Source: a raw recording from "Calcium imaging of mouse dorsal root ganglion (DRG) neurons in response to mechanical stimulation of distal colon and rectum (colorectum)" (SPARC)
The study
The authors record from DRGs kept connected to the colorectum ex vivo, to characterise how colorectal afferents respond to mechanical stimuli (distension, mucosal shear) and to chemicals, and where their cell bodies lie in thoracolumbar and lumbosacral ganglia.

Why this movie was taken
It is one of many recordings, made across animals, ganglia and stimuli; nobody chose it for what it shows. It films the L6 DRG of mouse 20200124 (female, 14.8 weeks, saline group). The file name indicates mucosal shear, fluid flow along the colorectal lining; 'lyr2' probably means a second focal layer. VGLUT2 neurons express GCaMP6f (brighter when calcium rises); only a small share serve the colon. Widefield. Top panel: fluorescence as deposited, reduced in size. Bottom panel: same field, aligned, each spot's rise over baseline relative to its surroundings (black none, white 4%), lightly smoothed in space and time; it hides field-wide changes, and movement, focus shifts or debris can light it up. 175 frames, 0 to 34.8 s, one kept in 12, so brief events can be missed. Stimulus onset and scale are not recorded.

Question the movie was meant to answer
Do any neurons in this ganglion change their calcium signal during the mucosal shear recording, and if so which ones, when and for how long?

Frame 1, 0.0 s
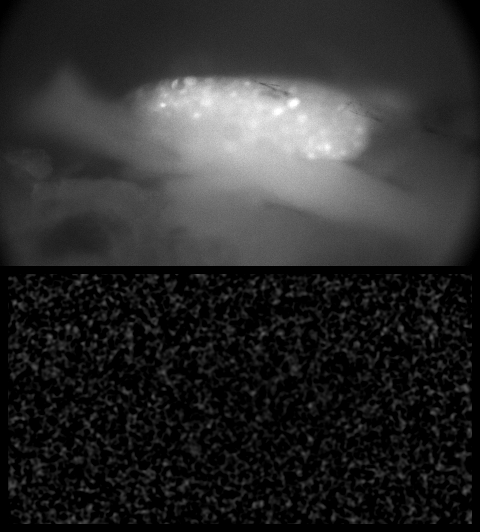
The L6 ganglion holds the cell bodies of sensory neurons whose single axon splits, one branch running to peripheral targets and the other to the spinal cord. A small share of them serve the colorectum, from L6 mainly through the pelvic nerve in mice. Fluid shear along the lining should open mechanically gated channels in the sensitive endings, directly or through signals from the epithelium. If the resulting spikes reach the ganglion and invade the soma, voltage-gated calcium channels open there and GCaMP6f brightens quickly, then fades over roughly a second or more as calcium is cleared. The soma therefore gives a delayed, smoothed report of firing at a distant ending.

At this moment the neurons appear to be at rest. Rounded somata stand out near the ganglion's upper margin and at one end, above a glow that probably comes from out-of-focus neurons and axons, while dimmer tissue, probably nerve or root, extends beyond the ganglion. The brightest somata need not be active: high GCaMP6f expression, sharper focus, or raised calcium in an injured cell would look the same in one frame. The change map shows only fine noise inside and outside the ganglion, with no soma-sized rise, so no neuron is detectably responding yet.

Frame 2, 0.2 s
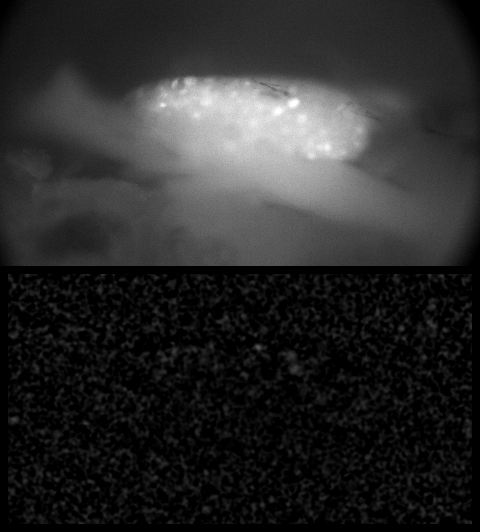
The ganglion's neurons still appear to be at rest, with no soma clearly raising its calcium over these 0.2 s. The somata along the upper margin and at the ganglion's end keep essentially the same resting GCaMP6f brightness.

The change map has only a few faint patches, barely above the noise. Two lie at and just beside the brightest soma, and another follows the dark fibre on the ganglion's surface. A slight shift of a bright cell or of the fibre would probably produce this pattern, because edges with strong contrast turn small movements into apparent rises.

A weak calcium rise in the brightest neuron remains possible. GCaMP6f brightens within tens to hundreds of milliseconds of a burst of spikes and fades more slowly, so a real response should grow or persist across the next frames, fill the soma's outline and leave the fibre unchanged.

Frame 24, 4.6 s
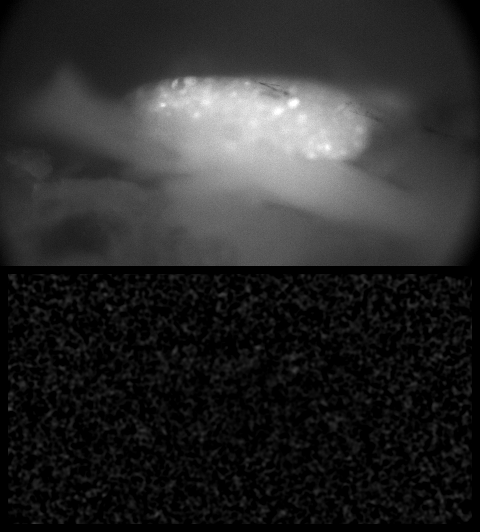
The neurons remain at rest through the first 4.6 s, with no soma showing a calcium rise that builds and then decays. The brightest soma keeps flickering weakly in the change map but never grows or fills its outline, and it is barely above noise now. This weakens the earlier possibility that it was starting to respond and favours slight movement at a high-contrast edge.

One small spot appears around 2.4 s at the ganglion's upper margin, near the cluster of somata at the end opposite the bright terminal group, and has faded into the noise by 3.2 s. A short burst of spikes could give a GCaMP6f transient this brief, but the spot looks smaller than a soma and sits where tissue meets dark background, so movement or noise is at least as likely.

Either the shear has not started, or the colonic afferents in this focal layer are not yet firing enough to raise somatic calcium detectably.

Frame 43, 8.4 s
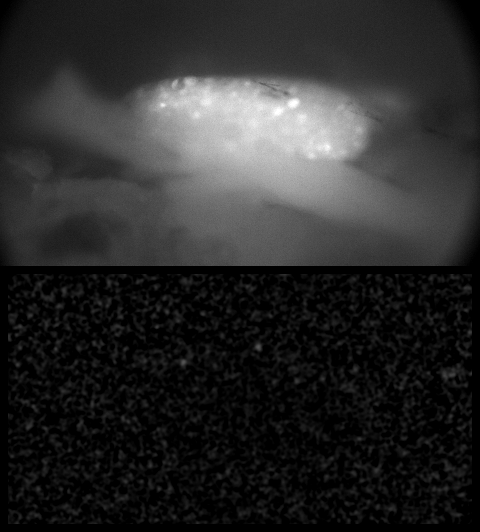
Two neurons may now be firing briefly, one after the other, though neither gives a sustained response. The first lies inside the ganglion, between the brightest soma and the terminal group: its signal emerges by about 5.2 s, is strongest from 5.8 to 6.2 s at roughly 2% above baseline, and is nearly gone by 7.2 s. That timing fits a short spike burst opening somatic calcium channels, then clearance, and the spot is about the size of a small soma. The second, just below the brightest soma, emerges at 6.4 s as the first fades, peaks at 6.8 s, rises again more weakly near 7.8 s and is dimmer by 8.4 s, so it may have received two closely spaced bursts.

The spot at the upper margin, prominent at 7.2 s, is less convincing because it keeps returning at the end of the dark fibre, where slight movement could produce it. A patch beyond the ganglion, near drifting debris, is probably not neuronal.

The staggered timing argues against one shared shift. If real, these could be sparse shear-evoked or spontaneous firing; without the stimulus onset, the two cannot be separated.

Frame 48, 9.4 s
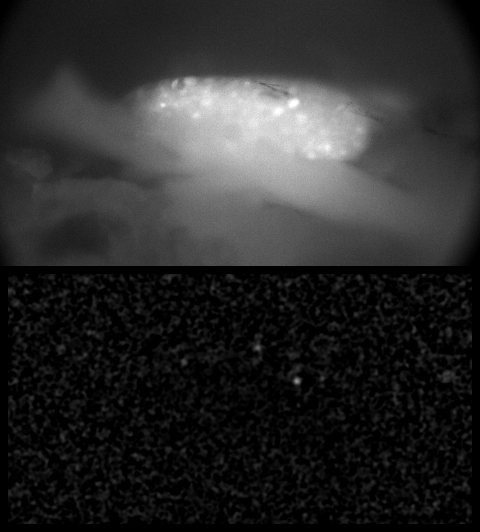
One neuron inside the ganglion, just below the brightest soma on the side toward the terminal group, has probably begun another burst of firing. Its spot is weak at 8.6 to 8.8 s, strengthens at 9.0 s and is the strongest in the map by 9.2 and 9.4 s. This fast rise at a fixed, compact spot fits spikes opening somatic calcium channels faster than calcium is cleared. The rise is only a few percent, perhaps because out-of-focus glow dilutes it. This is the place that rose at 6.4 to 8.0 s, so the same cell is probably firing again, which strengthens the case for a real neuron. The 5.2 to 7.2 s candidate is a different spot, more than two soma widths away toward the terminal group, and stays weak here. How the new rise decays is the next test.

A weaker spot among the somata at the opposite end persists throughout without a clear rise, so it is undecided. The spot at the fibre's end also persists, but a faint streak along the margin at 8.8 to 9.0 s favours movement there. Most neurons stay quiet.

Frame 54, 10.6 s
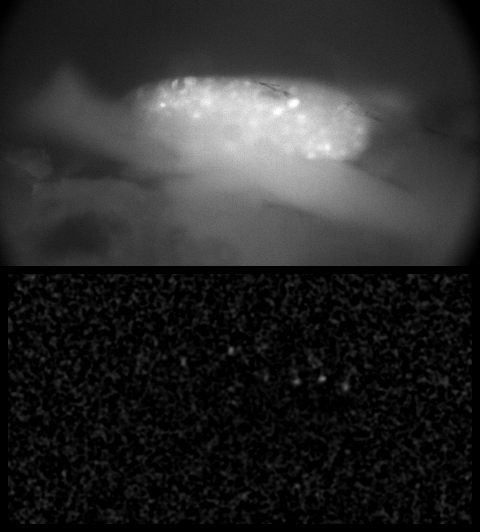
Several neurons now probably carry small, overlapping calcium rises, as if several sensory axons were bringing in spikes at slightly different times. The cell below the brightest soma dims from its 9.4 s peak over about half a second but stays above baseline to 10.6 s, so calcium is probably being cleared while some firing continues. Toward the ganglion's end, the candidate of 5.2 to 7.2 s rises again at exactly its earlier position, building from 9.6 s and clearest at 10.4 to 10.6 s; that return makes a real neuron more likely. A third spot emerges at about 9.8 s and holds from 10.2 to 10.6 s. It lies near a dark fibre with a faint streak beside it, so movement could contribute.

At the upper margin, the spot at the fibre's end fades by 10.4 s as another, nearer the opposite end, rises from about 9.6 s to roughly 2% above its neighbourhood; movement remains possible for both.

DRG somata have almost no synapses with each other, so the stagger more likely reflects separate or partly shared afferent input than spread through the ganglion. Increasing shear would fit, but so would spontaneous firing.

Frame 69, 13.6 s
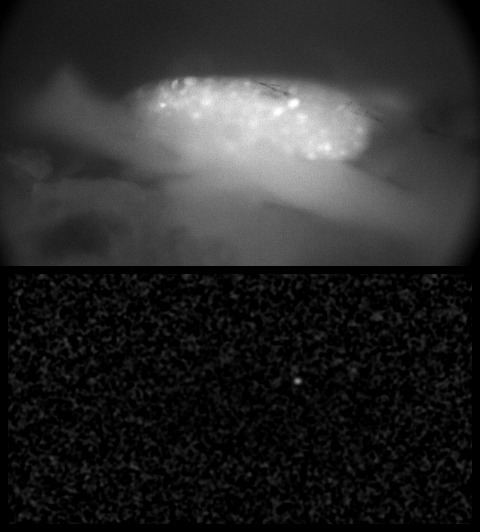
One neuron, the cell just below the brightest soma, now stands out as the best candidate for sustained firing. Its signal strengthens from 10.6 s to a peak near 11.6 s, weakens to 12.4 s, recovers to a second peak near 13.0 s and is fading again at 13.6 s. It has been detectable, with dips, since about 6.4 s and averages about 3% above baseline here. That is longer than GCaMP6f takes to fade after one burst, 1 to 2 s in this preparation [PMC6513768], so calcium is probably being replenished by repeated spikes.

The other candidates, toward the terminal group and along the upper margin, nearly all fade at 12.0 s, return together at about 12.4 to 12.6 s and are weak by 13.2 s. Acting in step could mean a shared tissue disturbance. But the ganglion hardly shifts here, and an in-plane shift of that size would change these spots by only a few tenths of a percent, less than the 1 to 2% seen. Afferents from the same organ can also be driven together by one change in flow or muscle tone, so common input is an equally open explanation. The persistent cell does not follow the others' dip at 12.0 s, which favours an independent signal in it.

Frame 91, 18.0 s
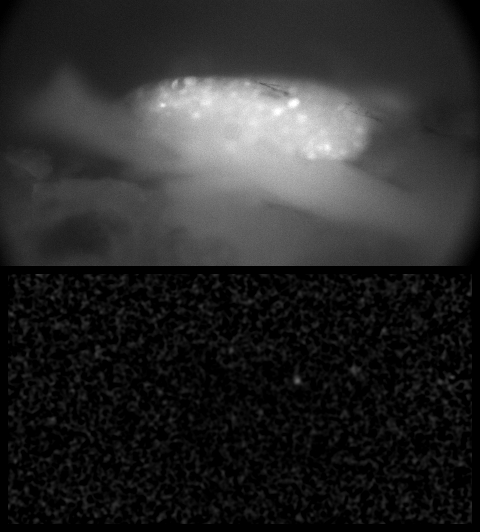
The candidate neuron below the brightest soma has probably stopped its sustained activity and then fired again briefly. Its signal weakens by 14.4 s, is lost in the noise from 15.0 to 16.6 s, returns within about 0.4 s as a compact spot at 17.0 to 17.2 s, and is only slightly weaker at 18.0 s. Fading within about 1.4 s fits calcium clearance once spikes cease, and the return at the same place, again about 2% above baseline, fits a new burst.

While the cell is undetectable, faint spots appear at the two dark fibres on the ganglion, which are probably not neuronal. A tissue shift could in principle brighten the fibres and this soma in turn, but the two do not simply alternate: the spot by the fibre toward the terminal group is visible with the cell at 14.4 s and again at 18.0 s. The measured shifts are also far too small to make a 2% rise here, so renewed firing is the better reading, though a change in depth is harder to exclude. Other neurons show no convincing response.

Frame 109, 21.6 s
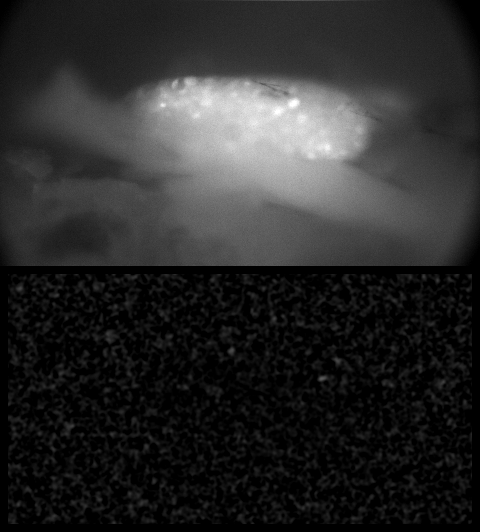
The candidate neuron below the brightest soma has returned to baseline and stays there, so its firing around 17.0 to 18.2 s was brief. Its signal is weak at 18.6 to 19.0 s, gone by 19.2 s and still absent at 21.6 s. Loss over about a second fits calcium clearance.

The ganglion is nearly silent from 19.2 to 20.4 s, apart from a faint flicker near 19.6 to 19.8 s, between the brightest soma and the dark fibre toward the terminal group. By 21.6 s a small spot is clearer there, with a weaker one nearer the upper margin and another along that margin toward the opposite end. It holds the position of the candidate that rose at 5.2 s and again from 9.6 s, so a new, weak burst in that same neuron is the likelier reading; the spot nearer the fibre at about 21.0 s is a separate one. Several weak spots appearing together still leave a shared disturbance, or shared input, possible. No neuron shows a sustained response in this interval.

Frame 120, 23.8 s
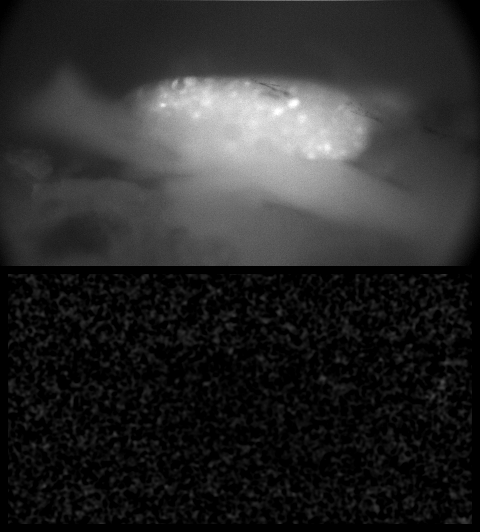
One neuron, between the brightest soma and the dark fibre near the terminal group, has probably fired a brief, weak burst. Its compact spot holds the same position from 21.6 to 22.4 s, is clearest near 22.2 s at about 2% above baseline, drops toward the noise by 22.8 s, then flickers back faintly at 23.4 s and is weak at 23.8 s. This is the third clear rise at that exact place, after those starting at 5.2 and 9.6 s, and it outlasts the weaker spots along the upper margin; both favour a real calcium rise.

Loss within about 0.4 s is fast for GCaMP6f, though a signal this small needs only slight decay to vanish. No distinct soma is visible at the spot, so a small or deeper neuron is likely; the low contrast there also gives tissue movement little to act on.

The earlier candidate below the brightest soma stays silent. The patch beyond the ganglion at 23.4 to 23.8 s lies near drifting debris and is probably not neuronal. The rest of the ganglion is at baseline, with no sustained or recruited response.

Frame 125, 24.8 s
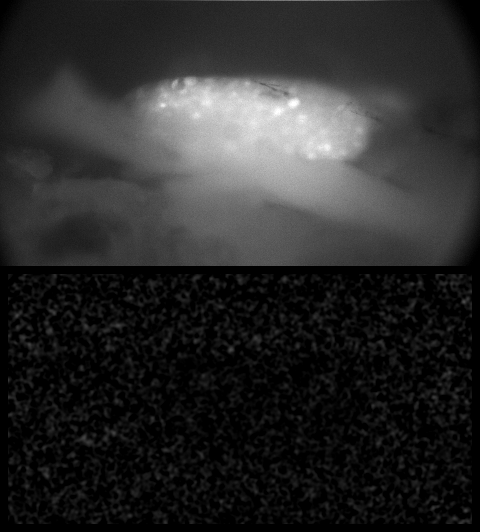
The L6 neurons are back at rest, and no soma shows a convincing calcium rise during this second. The weak candidate between the brightest soma and the dark fibre near the terminal group is still faintly traceable to about 24.2 s, then lost in the noise by 24.4 s, so any firing there has ended or is too sparse to detect. The patch near the drifting debris fades at about the same time, which slightly weakens the case for independent neuronal activity. The faint patches at 24.8 s include one in dim tissue outside the ganglion, so they are no better than background flicker.

The candidate below the brightest soma also stays silent. If shear is on, this argues against strong, sustained firing by neurons visible in this layer. Rapidly adapting afferents, a few spikes too weak to raise somatic calcium detectably, or responders outside the focal layer remain possible.

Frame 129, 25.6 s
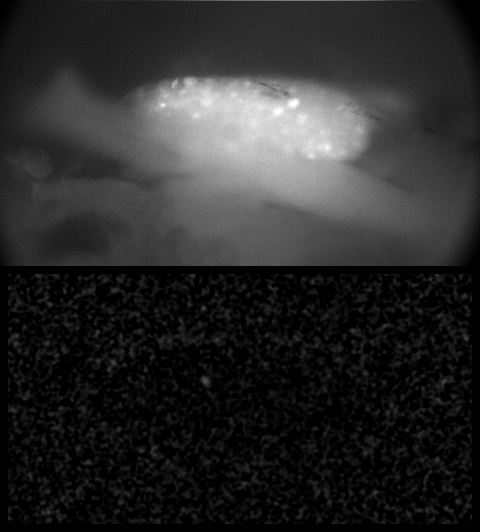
A different neuron has probably begun a brief burst of firing, this time on the inner side of the soma cluster at the end opposite the terminal group. Its signal is absent at 24.8 s, emerges at 25.0 s, is clearest around 25.2 to 25.4 s, and is slightly smaller but still present at 25.6 s. A compact, soma-sized spot that rises within about 0.4 s and stays in place fits spikes opening somatic calcium channels. The rise is only about 1 to 2%, and the spot lies just beside a visible soma, so it may be a dimmer or deeper neighbour, or that soma's edge shifting slightly.

The candidate between the brightest soma and the dark fibre near the terminal group also flickers at 25.0 to 25.2 s, as does a patch beyond the ganglion, so some shared movement is possible. Both fade by 25.6 s while the new spot persists, favouring a local calcium rise. Its decay will be the test; the other neurons stay quiet.

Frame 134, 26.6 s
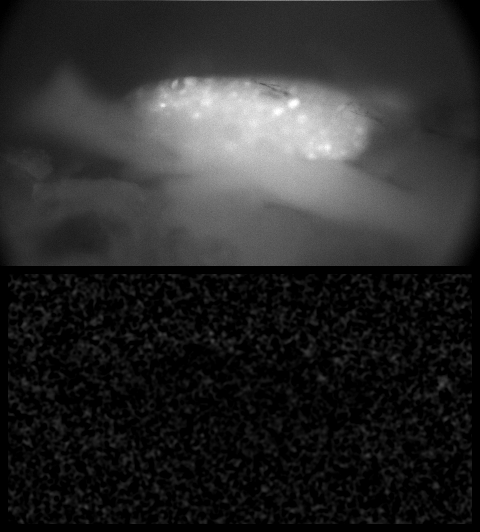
The neuron on the inner side of the soma cluster opposite the terminal group may have finished a brief burst and be clearing calcium. Its spot stays in place and nearly steady from 25.6 to 26.0 s, dims at 26.2 to 26.4 s and is close to the noise by 26.6 s. A rise within about 0.4 s, then a fade over roughly a second, is the asymmetry expected when spikes briefly open calcium channels and pumps and buffers then remove the calcium. It is still weaker evidence than the two candidates nearer the brightest soma: the rise is only about 1.5% and has happened once, whereas theirs have repeated at the same places. A slight focus change is not excluded.

The candidate between the brightest soma and the dark fibre near the terminal group returns faintly at 26.2 to 26.6 s. The strengthening patch outside the ganglion lies near the drifting debris and is probably not neuronal. No other neuron is clearly recruited.

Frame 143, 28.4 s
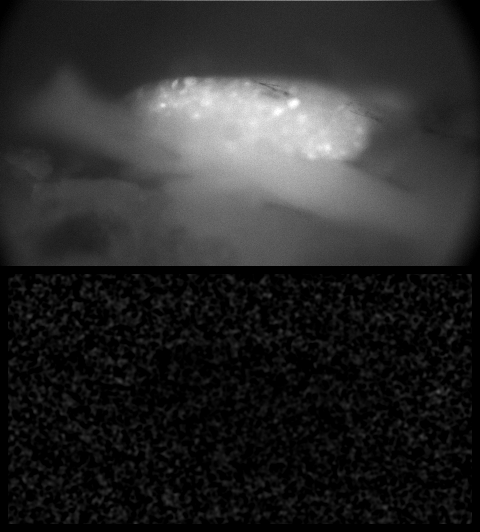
The ganglion's neurons settle back to rest, and no soma in this layer shows a clear calcium rise from about 27.6 to 28.4 s. The candidate between the brightest soma and the dark fibre near the terminal group rises once more, weakly, at 26.8 to 27.0 s and fades by about 27.6 s. A second small spot nearer the upper margin comes and goes with it, as at 21.6 s. Shared input to two neurons or a small disturbance of the tissue could pair them. The candidate's own site has little contrast for movement to act on, so this pairing does not outweigh its repeated rises at one fixed place.

The spot in the opposite soma cluster does not fully return after its 25 s transient: it settles about 0.5% above its earlier level. Incomplete calcium clearance could leave that, but so could a slow drift in focus, which weakens it as a candidate. The patch near the drifting debris outlasts the ganglion's spots, fading only by about 28.4 s, and is probably not neuronal.

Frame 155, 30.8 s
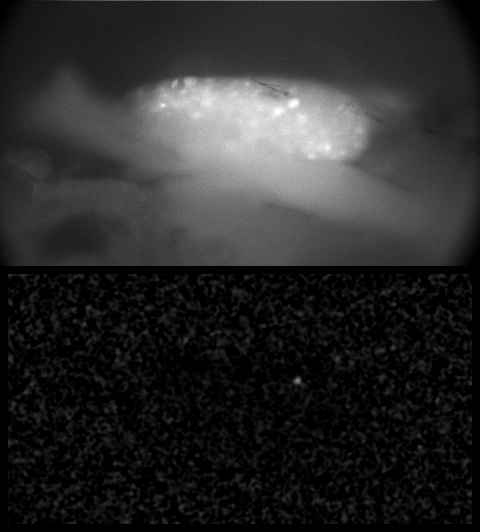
The neuron just below the brightest soma has probably begun firing again, after about 10 s of quiet. Its calcium signal is only faint from about 28.8 to 29.4 s, climbs steeply from 29.6 to 29.8 s, is strongest near 30.4 s and still strong at 30.8 s. A rise spread over a second or more that then holds at about 2.5% above baseline suggests several spikes arriving in succession, with calcium entering the soma about as fast as it is removed.

The spot is compact, stays in place and is nearly alone: both dark fibres and the other bright somata remain close to noise. That makes shared tissue movement unlikely. The spot is smaller than the larger visible somata and lies in the gap between the brightest soma and a fainter one beneath it, overlapping the fainter soma's margin. Neither of those somata brightens with it, and no matching dark side appears as it would if an edge had shifted, so a separate small neuron fits best.

One neuron returning at irregular intervals, with none clearly recruited beside it, fits spontaneous firing as well as a shear response.

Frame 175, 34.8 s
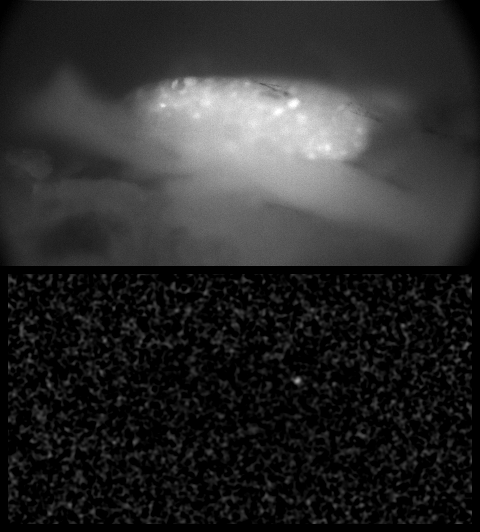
The neuron just below the brightest soma probably fires a further burst before the recording ends, with calcium still raised. Its signal is still strong at 31.4 s, dims by 32.2 s and stays fainter but in place through 33.4 s, then is clear again at 34.0 to 34.8 s. That sequence fits calcium being cleared as firing slows, then entering again with new spikes. Noise also rises across the whole map at 34.8 s, probably because smoothing has fewer frames at the end, but the spot was already back at 34.0 s.

No other soma clearly joins, and the dark fibres stay near noise, which strengthens the case for a real neuron. Over the recording, this cell is the best candidate, active with dips from about 6.4 to 14.8 s, again at 17.0 to 18.2 s, and from about 29 s to the end. The cell between it and the fibre near the terminal group is second, with rises at 5.2 to 7, 9.6 to 11.8 and 21.4 to 22.6 s and fainter returns until about 27 s. The single 25 s rise in the opposite cluster is weaker. Without the stimulus timing, none can be called shear-responsive.

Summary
DRG neurons carry spikes from peripheral endings toward the spinal cord. Spikes that invade the soma open voltage-gated calcium channels, so GCaMP6f brightens and then fades as calcium is cleared, within 1 to 2 s in this kind of preparation [PMC6513768]. Over 34.8 s, most visible L6 neurons stayed at baseline.

Two small, dim cells were the best candidates for activity. The first, just below the brightest soma, rose at 6.4 s, stayed raised with dips, peaked near 11.6 s and faded by about 15 s. It returned at 17.0 to 18.2 s, was silent from about 19 to 28 s, then rose again from about 29 s, dimmed near 32 to 33 s and was still raised at the end. The second, between it and the dark fibre near the terminal group, rose at about 5.2 to 7, 9.6 to 11.8 and 21.4 to 22.6 s, with faint returns until about 27 s. Both rises are compact, keep their positions and reach about 2 to 3%, several times what the measured in-plane shifts could produce. Both places, and weaker spots at the upper margin and in the opposite soma cluster, also lit up in three other recordings of this ganglion. That argues for cells fixed in the tissue. Spots at the dark fibres or debris remain doubtful.

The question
The movie answers this partly. Two neurons probably changed their calcium signal: the cell below the brightest soma, for about 8 s from 6.4 s (11.6 s frame), about 1 s from 17.0 s, and at least 5 s from about 29.6 s (34.8 s frame); and the cell toward the terminal group, for about 1 to 2 s each time from 5.2 s (6.0 s frame), 9.6 s and 21.4 s. Weaker spots at the upper margin and in the opposite cluster rose with them at about 10 to 11.6 s. Another spot on that cluster's inner side rose once at 25.0 s but did not fully return or recur elsewhere, so it is doubtful. At 0.0 s none is visible. Whether shear caused the rises cannot be answered without its onset; focus changes are not fully excluded, and field-wide changes are hidden.

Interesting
1. The two main candidates behave differently. The cell below the brightest soma returned here after about 10 s of quiet, and in another shear recording of this ganglion it was active from the first frames, which suggests spontaneous or ongoing firing. The other cell was silent for the first 4 to 5 s in both recordings and was raised for more than 10 s in the other, which would fit a response to flow. I am fairly sure both are neurons and unsure of the cause. Full-rate traces, a recording without flow and repeated timed shear would separate these.

2. Both cells also lit up in recordings that probably show distension. Some L6 colorectal afferents, the muscular-mucosal class, respond to both shear and distension [PMC6513768]; spontaneously firing neurons of any target would also appear in both. The test is whether each cell's rises lock to timed shear and to each pressure step, with colonic tracing to confirm its target.

3. Several weaker spots faded at 12.0 s and returned by 12.6 s in step. One stimulus driving several afferents, muscle contraction, coupling between neurons or a small tissue disturbance could all do this. The main candidate did not share that dip and rose almost alone at 29.6 s, so coupling is not general. I am only modestly sure. Recording colonic pressure, adding a calcium-independent reference and blocking gap junctions would separate these. The brightest somata showed no convincing rise, but two sit at the top of the fluorescence panel's range, so small rises could be missed.

